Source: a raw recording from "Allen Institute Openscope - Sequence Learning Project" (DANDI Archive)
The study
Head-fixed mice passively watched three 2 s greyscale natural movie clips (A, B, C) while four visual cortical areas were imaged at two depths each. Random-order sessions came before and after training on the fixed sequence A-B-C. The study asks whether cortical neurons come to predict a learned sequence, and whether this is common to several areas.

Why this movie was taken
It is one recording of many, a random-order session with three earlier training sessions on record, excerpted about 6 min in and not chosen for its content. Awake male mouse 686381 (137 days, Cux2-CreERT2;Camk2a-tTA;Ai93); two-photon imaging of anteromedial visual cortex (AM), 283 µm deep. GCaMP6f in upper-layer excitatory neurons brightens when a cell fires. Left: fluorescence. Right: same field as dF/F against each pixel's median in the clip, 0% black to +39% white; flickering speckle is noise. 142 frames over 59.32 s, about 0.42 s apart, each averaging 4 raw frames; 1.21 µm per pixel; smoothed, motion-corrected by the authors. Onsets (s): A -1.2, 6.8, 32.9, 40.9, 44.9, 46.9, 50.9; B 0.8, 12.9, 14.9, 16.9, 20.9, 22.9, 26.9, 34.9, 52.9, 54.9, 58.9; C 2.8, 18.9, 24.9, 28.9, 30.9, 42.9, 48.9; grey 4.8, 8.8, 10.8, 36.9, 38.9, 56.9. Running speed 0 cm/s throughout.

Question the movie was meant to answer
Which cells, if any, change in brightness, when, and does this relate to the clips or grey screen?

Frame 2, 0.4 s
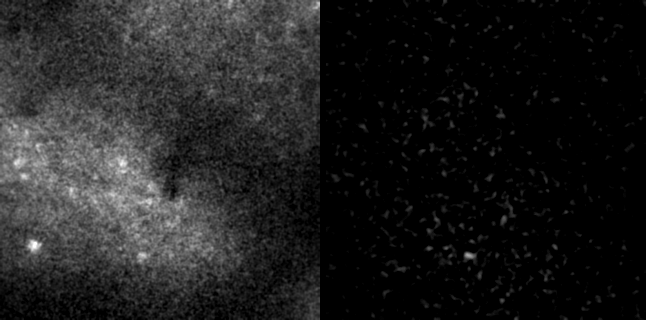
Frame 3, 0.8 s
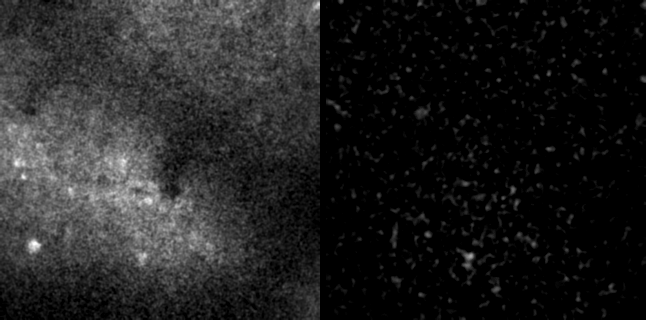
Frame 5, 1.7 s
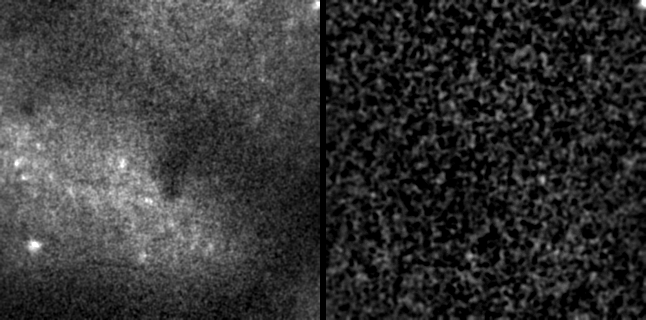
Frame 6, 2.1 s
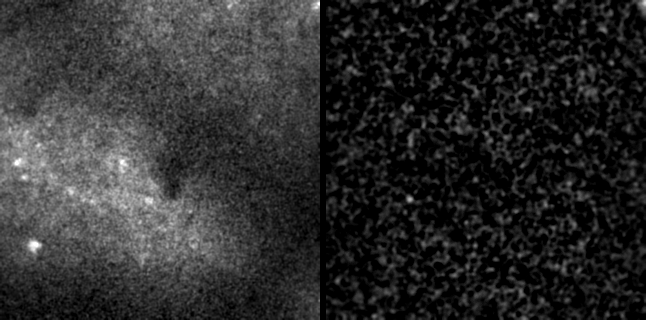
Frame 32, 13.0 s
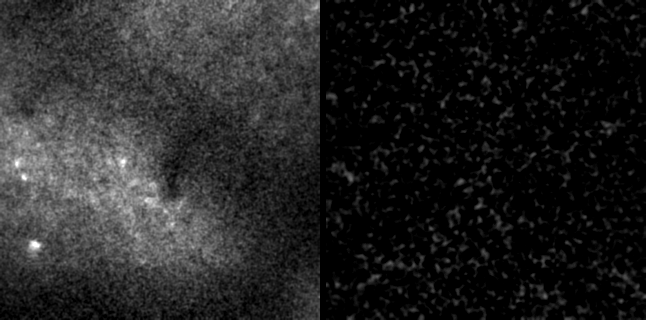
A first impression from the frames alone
Early 'band profiles' lie on two dendritic branches of the bright cell, which was quiet at its soma. Seen: the profile active at 6.7 s lies, within about the blur of the image, on the long dendrite that fills at 55.5 s. At 10.1 s the same spot is active together with a second spot, which lies on the shorter sister branch. The soma shows no dF/F rise at either time. The notes treated these as separate band profiles. Inference: they may be local dendritic calcium events (clustered input or branch spikes) that did not fire the soma, followed by the event beside the soma at 10.5-11.8 s and the somatic rise at 13.5 s. Chance overlap with boutons or processes of other cells in the dense band is the main alternative.

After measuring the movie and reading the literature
Flashing spots beside a dendrite probably belong elsewhere
Two small spots flashed close to a bright neuron's dendrites while its cell body stayed quiet, but both sit slightly to one side of the branches and the main one never spread along its branch, so they more likely belong to other cells, although inputs onto the dendrite's edge cannot be excluded.

A piece of dendrite can show a calcium rise without the cell firing, and the first reader proposed that two small flashes were such events. Whether the spots belong to that cell cannot be settled here: it would take a z-stack and the full-resolution, full-rate session.

The flashes are real. P1 brightens at 6.7 s and at 9.2 s, when P2 joins in the same frame; P1 recurs without P2 at 31 s. In 14 of 14 frames across the first two events, unsaturated soma pixels stay within 3% of rest, although the same trace registers later firing. Local shifts of 0.1 pixel or less rule out drift.

Ownership is the problem. Both spots lie beside, not on, their branches. I injected dendrite-confined events into quiet frames with matched averaging: none of 600 per condition lay as far to the side as P1 in 3 of 3 episodes, and none of 600 as far as P2. P1 is also too wide for the dendrite in 2 of 3 episodes; the third is marginal. P1's signal does not travel along the branch, nor is there any on the path joining the spots, while the global event is plain on both. Resolution is limited: 1.21 µm pixels, smoothing and four-frame averaging could merge spines with neighbouring processes, hide brief spread, and project another cell's process onto this dendrite. These controls test shaft events only, so spines to one side remain possible.

Several results go against my reading. P1 and P2 co-vary more than 114 of 114 circular shifts, largely through one event. P2's width matches a dendrite. Events lie on the tree slightly more often than on moved copies at 3-4 pixels, uncorrected, but not at 2 pixels. In the same field five days earlier P1 flashed three times and mapped onto the dendrite line within about a pixel of registration error; at one flash the soma also rose 6.6%, that movie's largest value, and two of the three came while the mouse ran. Over that whole movie P1 and soma are uncorrelated (r=0.014). So persistence does not separate the accounts.

I conclude that P1 is more likely another cell's profile (about 75%), P2 less surely so (about 60%). The proposed sequence toward somatic firing rests on one ordering and is unsupported.

This covers two spots beside one cell. The nearest paper I opened (PMC6821494) reports local events confined to spines or segments, with events independent of global ones rare, so the claimed kind is known and nothing here is established as new. The record does not mention it, and no source paper was found.

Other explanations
(a) Local events in spines or a short segment of the bright cell, about 20%. For: nearness to two branches, silent soma here, P1-P2 co-activity, persistence of P1, the +6.6% soma rise at frame 104 of the earlier session. Tree-count test: 4 events against 1.0-1.3 at 3 px (P=0.037-0.045) and 4 sites against 1.0-1.3 at 4 px (P=0.010-0.024). Against: 1 event against 0.7-0.9 at 2 px (P=0.44-0.52), and above z=8 P=0.07-1.0; uncorrected. Offset and lack of spread argue against a shaft or branch event; the controls injected only shaft-confined events, so they do not exclude spines to one side.
(b) P1 and P2 are swellings of one horizontal process of a third cell, about 25%, counted within the leading account. For: same-frame rise, r=0.36, and P1's long axis points at P2. Against: no bridging signal (1.66% against 0.51±2.44, P=0.25), and P1 fires without P2 at 6.7 and 31 s.
(c) Motion, focus or display artefact: under 2% in the main movie (no running, shifts ~0.1 px or less). More possible for the two running-time flashes in the earlier session.
(d) Prelude to somatic firing at 13.5 s: under 5%. One ordering, no repeat; the 'beside the soma' site is 13 px (16 µm) from the soma centre; the somatic rise is one 13% frame.

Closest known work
Nearest: PMC6821494 (Kerlin et al. 2019, opened in passages). Mouse motor cortex, layer 2/3 and 5 dendrites: some activity confined to single spines or segments, while events not coincident with global ones were rare; clustering over about 10 µm. Same: soma-silent local events as a class. Differs: resolved spines with simultaneous soma imaging. Left as new here: nothing established; at most one candidate site active in two sessions.
PMC6974354 (opened in passages): V1 layer 5 tufts, about 3% of transients branch-specific; cites layer 2/3 local-spike reports (Smith 2013, Palmer 2014; not opened).
PMC6664352 (opened in passages): review; axonal, spine and dendritic signals differ in origin.
PMC10192216 (opened in passages): OpenScope data, same mouse line; apical dendrite segments are elongated and often intersect one another.
PMC9233502 and PMC12121936: abstracts only.

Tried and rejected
Tree counts against rotated or shifted copies: tolerance-dependent and uncorrected. Soma-centre trace: clipped, replaced by an unsaturated ring. Bridging corridor: nothing. Tree test in rec_16015270: underpowered. First width control (40 per setting, not matched for averaging) replaced by the matched one, which weakened the width claim from 3 to 2 of 3 episodes. 'Same sideways shape five days earlier': withdrawn in part, since one-dimensional widths there scatter from 3.6 to 7.0 px although two-dimensional fits gave sigma 3.9-4.3 x 2.6-2.9. 'No somatic event five days earlier': withdrawn because of frame 104. Stimulus link not claimed: P1 rises from about 5-6 s in grey, at 9.2 s in grey and near a C onset at 31 s.

